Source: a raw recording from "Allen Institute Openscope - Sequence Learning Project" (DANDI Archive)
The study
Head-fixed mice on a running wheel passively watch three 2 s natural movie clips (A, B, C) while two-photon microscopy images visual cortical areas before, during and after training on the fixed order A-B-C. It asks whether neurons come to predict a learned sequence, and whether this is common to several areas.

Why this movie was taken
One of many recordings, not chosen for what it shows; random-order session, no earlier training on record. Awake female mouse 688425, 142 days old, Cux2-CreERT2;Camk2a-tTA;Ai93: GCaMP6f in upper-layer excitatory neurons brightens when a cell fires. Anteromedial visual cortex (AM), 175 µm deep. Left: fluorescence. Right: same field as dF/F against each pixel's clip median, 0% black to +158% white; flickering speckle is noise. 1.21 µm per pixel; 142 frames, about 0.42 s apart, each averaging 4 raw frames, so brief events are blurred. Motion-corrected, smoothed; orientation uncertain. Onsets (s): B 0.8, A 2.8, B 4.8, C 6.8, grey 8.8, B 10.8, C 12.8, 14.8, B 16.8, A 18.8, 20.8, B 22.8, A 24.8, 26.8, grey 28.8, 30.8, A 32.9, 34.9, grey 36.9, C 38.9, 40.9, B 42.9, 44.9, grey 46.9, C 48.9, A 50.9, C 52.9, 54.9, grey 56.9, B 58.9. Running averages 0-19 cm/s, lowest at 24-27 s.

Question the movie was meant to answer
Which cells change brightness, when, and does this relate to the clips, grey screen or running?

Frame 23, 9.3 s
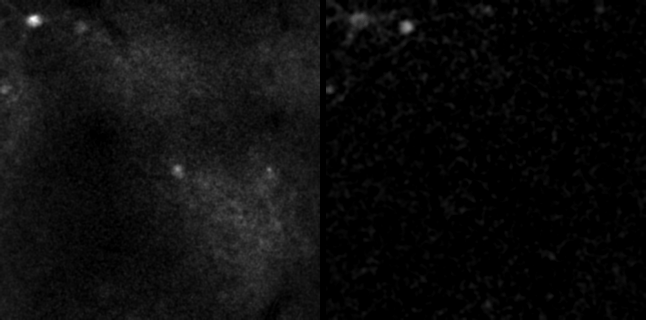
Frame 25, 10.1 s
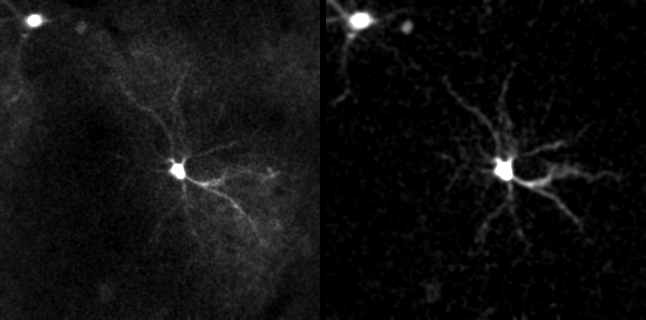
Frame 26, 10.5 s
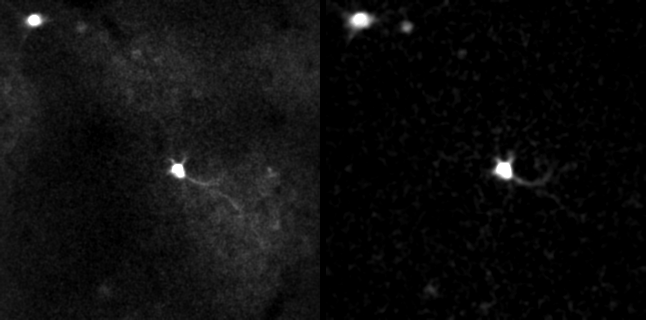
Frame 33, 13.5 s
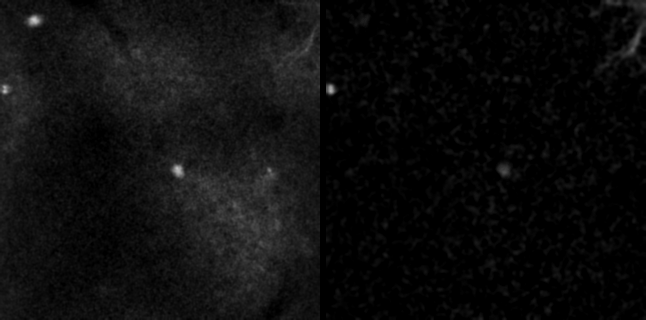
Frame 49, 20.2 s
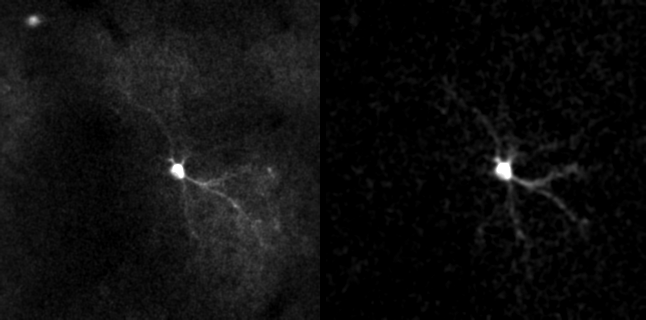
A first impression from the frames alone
Central neuron bursts about 1 s into grey only when grey follows clip C. Seen: two grey periods directly follow C (onsets 8.8 and 56.9 s). In both, the central neuron goes from its median to a whole-tree burst 0.9-1.2 s into grey. The other four grey presentations follow A (28.8, 36.9 s), B (46.9 s) or grey (30.8 s), and none has a burst at that phase. The grey-on-grey one has a burst at 1.6 s. The notes pooled all greys as 'three of six, not reliable'; sorting by history shows a possible pattern. Inference: this could be a delayed C-offset response, a trace of C carried into grey, or mismatch firing when C is not followed by a picture. That would matter to a sequence study because it precedes training. Two cases cannot exclude chance, the pattern was found after looking, and the bursts in A show that C-to-grey is not the only condition.

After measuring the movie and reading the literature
One cell's blank-screen bursts: no proven link to C
One visual-cortex neuron in one mouse fired in both blank screens that followed movie C, but it fired just the same in a blank after a blank, and four days later it missed one of two blanks after C and fired in blanks after other movies, so a special role for C is not shown.

First, what could not be done: the finding needs the whole random-order session, with running and pupil. Only one minute of it is available, so two C-to-grey trials carry the claim.

One neuron in this AM field fires rare bursts that light its whole dendritic tree. The reader proposed that it bursts about 1 s into grey only when clip C came before. I measured dendrites because the soma saturates. Both C-to-grey bursts are real: dendritic dF/F peaks at 0.92 and 0.67, first visible 0.88 and 1.16 s into grey; three other greys are flat. Movement at those frames is 0.1 px or less, and frame averaging only blurs timing by about 0.4 s.

'Only' fails in this same movie. The grey that follows grey bursts with onset 1.17 s and peak 1.59 s, the timing of the second C-to-grey burst. The reader set the peak of one against the onset of the other. The count is two of two against one of four (Fisher p 0.40).

The same neuron, identified by its dendrites, appears in rec_16015318 four days later. There it bursts in one of two greys after C and in three of seven others, following A or B; one of those began just before grey. Pooled: three of four against four of eleven, p 0.28. Counting only bursts that begin in grey gives p 0.24, or 0.077 if two neighbouring rises are merged. That last figure is the best case for C and still does not show it. Seven of seven changes from C to a picture in the main movie evoke nothing, which speaks against a plain offset response. Coincidences of this sort are common: five other, uncorrelated ROIs each have some different 'perfect' transition.

A simpler grey bias is possible but unproven. The dendritic signal is higher in grey over both movies (p 0.0007 to 0.006 by lag), yet burst onsets alone give p 0.024 to 0.10, and the second movie alone is not significant. The cell was chosen after looking, and the shift test is too liberal for other stimuli in this field. Speed alone does not set the bursts; eye movements and pupil are untested, and so is any mechanism.

The nearest paper I opened, PMC10849505, reports grey-responsive cells and cells timed within grey periods in V1 layer 2/3, before training as well. A grey-preferring cell would therefore be ordinary. The record reports no such result, and I found no paper on the dataset. The second movie follows training, so a preference lost with learning is not excluded.

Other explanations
1. Grey-responsive (or grey and late-A) cell, history irrelevant: about 40%; counts above. Peak counts by stimulus, both movies: grey 7/15, A 4/13, B 1/13, C 0/17, with neighbouring windows able to share a burst.
2. Sparse or state-linked bursting with chance alignment: about 47%. For: 5 bursts in 59 s; some transition type of two or more trials is fully hit in 6.6-7.9% of random trains with a sliding window; five other ROIs in the main movie, uncorrelated with this neuron (-0.08 to 0.01), each have a different 'perfect' transition (gC, BC or CB). Against: both C-greys hit has p 0.011 before, 0.034 after allowing any transition type in a fixed window, and the grey signal test above.
3. C trace, or mismatch when C is not followed by a picture: about 10%. For: 2 of 2 in main, 3 of 4 pooled, lowest Fisher p 0.077. Against: grey-after-grey burst at the same phase, a missed C-to-grey later, bursts after A and B. On day 142 the order was random with no earlier training on record, so no learned expectation is known.
4. Plain C-offset response: about 3%. Against: 7 of 7 C-to-picture changes in main give peak D 0.05 or less; 7 of 7 in rec_16015318 give 0.21 or less. A picture could mask an offset response.
5. Running: speed alone does not set the bursts (bins 5-18 cm/s in main, near 0 to 20 cm/s later). Faster running changes, pupil and eye movements could not be tested.
6. Motion, focus or splice: below 1%.

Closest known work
PMC10849505 (opened in passages): mouse V1 layer 2/3 and ABCD grating sequences. Same: some cells are classed as gray responsive, and a subpopulation is active about 300 ms into the grey period between sequences, before training too. Differs: V1, 800 ms grey after a sequence, population averages, cells not tracked; this movie is AM, natural clips, random order, one cell. Nothing firm is left as new here; the only untested residue is dependence on the preceding clip.
PMC8397750 (abstract only): V1 responses to natural movies are sparse episodes with gain unstable over weeks. Differs: no grey-history test.
PMC11787536 (abstract only): omission responses in VIP and excitatory cells. Differs: familiar repeated images.
PMC10506534 (abstract only): saccade-responsive cells across visual cortex; a rival that cannot be tested here.

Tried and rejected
Soma trace: saturates and decays for about 5 s, replaced by dendrites. First mask in rec_16015318 included a neighbouring cell, replaced by the registered main-movie mask. Circular-shift p 0.0004 for 'both C-greys and no other grey': discarded, since the real data do not meet it (the grey-after-grey burst is a hit). Five-movie ROI screen: the five 'C-to-grey' ROIs of the main movie are all this neuron (correlation with its dendrites 0.64-0.97), so no second cell there shows the pattern; one other ROI in rec_16015318, at row 126 column 197, is hit after C and B. In the three different-field movies the event probability after C-to-grey is 0.007-0.065 over 1-4 trials, too few to use. Field mean in grey is -2.0% in main and +2.4% in rec_16015318, so no consistent field-wide grey signal. My first report gave the grey bias 65%; the onset test went against that and it is lowered to 40%.

